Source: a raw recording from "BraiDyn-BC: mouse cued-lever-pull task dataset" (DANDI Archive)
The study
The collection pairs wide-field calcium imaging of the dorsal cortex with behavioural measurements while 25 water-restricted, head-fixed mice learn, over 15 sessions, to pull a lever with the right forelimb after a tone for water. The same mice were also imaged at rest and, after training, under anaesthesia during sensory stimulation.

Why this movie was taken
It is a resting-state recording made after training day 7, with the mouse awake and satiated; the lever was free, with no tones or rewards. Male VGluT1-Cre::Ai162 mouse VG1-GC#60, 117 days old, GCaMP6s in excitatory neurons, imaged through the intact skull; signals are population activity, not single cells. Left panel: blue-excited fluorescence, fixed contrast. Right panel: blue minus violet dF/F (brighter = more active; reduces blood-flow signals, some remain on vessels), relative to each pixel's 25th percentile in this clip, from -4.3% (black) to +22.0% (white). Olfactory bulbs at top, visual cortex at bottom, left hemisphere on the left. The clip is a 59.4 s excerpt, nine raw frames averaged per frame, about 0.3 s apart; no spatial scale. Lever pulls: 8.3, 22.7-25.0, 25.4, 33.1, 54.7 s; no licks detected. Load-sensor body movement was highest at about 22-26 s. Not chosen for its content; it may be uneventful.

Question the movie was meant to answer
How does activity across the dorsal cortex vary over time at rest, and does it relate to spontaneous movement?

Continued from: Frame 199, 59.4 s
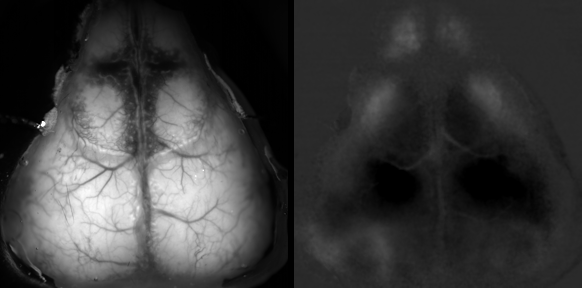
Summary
The mouse's excitatory cortical neurons, reporting population activity through GCaMP6s, moved repeatedly between a few largely bilateral patterns, probably coupled by callosal fibres and shared thalamic or arousal input. Somatosensory cortex rose broadly at about 8.4, 16.8, 22.8-24.6, 32.7, 48.6 and 55.2 s, each time with body movement on the load sensor. Activity narrowed to barrel-centred foci after several of these episodes, as at 9.9 and 25.8 s. The largest movement brought the strongest limb and trunk activation, peaking near 24.0 s.

In still periods other patterns appeared. Anterolateral frontal cortex was active on both sides six times (about 12.9, 19.5, 29.7, 36.6, 51.9 and 58.8 s), each 3-6 s after a somatosensory peak, plus a broader frontal burst at 5.4 s. Visual cortex surged mainly on the right at 35.4 s and in brief paired bursts at 38.7, 44.7, 46.8, 52.2 and 53.4 s. "Below baseline" is relative to each pixel's 25th percentile in this clip, so dips show relative lows, not proven inhibition, and late parietal dips depend strongly on the blood-flow subtraction.

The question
The movie answers largely, by correlation. Resting activity varies over one to several seconds, in patterns that are mostly, but not always, bilateral (16.5, 35.4, 45.6 and 59.4 s). Across 2 s bins, limb, forelimb and olfactory bulb activity followed body movement closely (rank correlations about 0.7-0.8), barrel cortex slightly less, while anterolateral frontal and visual cortex hardly did. Movement without a pull sufficed (16.8 and 48.6 s). Left forelimb cortex led the right by 2.5-5 points around the pulls at 8.3, 22.7, 33.1 and 54.7 s, but showed no new rise at 25.4 s. Exceptions exist, such as the parietal burst at 3.6 s. Some rises preceded pulls. Five pulls, coarse load values and no whisker, face or pupil record here prevent causal conclusions.

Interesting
1. Each movement bout is followed within seconds by a paired anterolateral frontal state in stillness. Parietal cortex is clearly low only at 58.8 s, slightly low at 12.6 and 19.5 s, and not at 29.7 or 51.9 s, so this is a sequence rather than fixed opposition. It could reflect orofacial activity after body movement. I am confident of the recurrence, not of the cause. Face video, more sessions and frontal silencing would test it.

2. Visual cortex fires brief paired bursts while the body is still, often turning into a trough, as at 38.7 and 53.4 s, and surges mainly on the right at 35.4 s. The paired bursts are as large or nearly so before blood-flow correction, so blood flow is an unlikely source. Eye movement, unequal eye input or spontaneous thalamocortical activity could explain them. Eye tracking, recordings in darkness and retinotopic mapping would separate these.

3. The olfactory bulbs brighten with every movement bout, but also without much movement at 35.4 and 57.6-58.8 s. Sniffing is the likeliest link. Their falls are fast, but cortex in other recordings falls about as fast, so speed alone does not show an artefact. Respiration recording and calcium-insensitive GFP controls would test this.

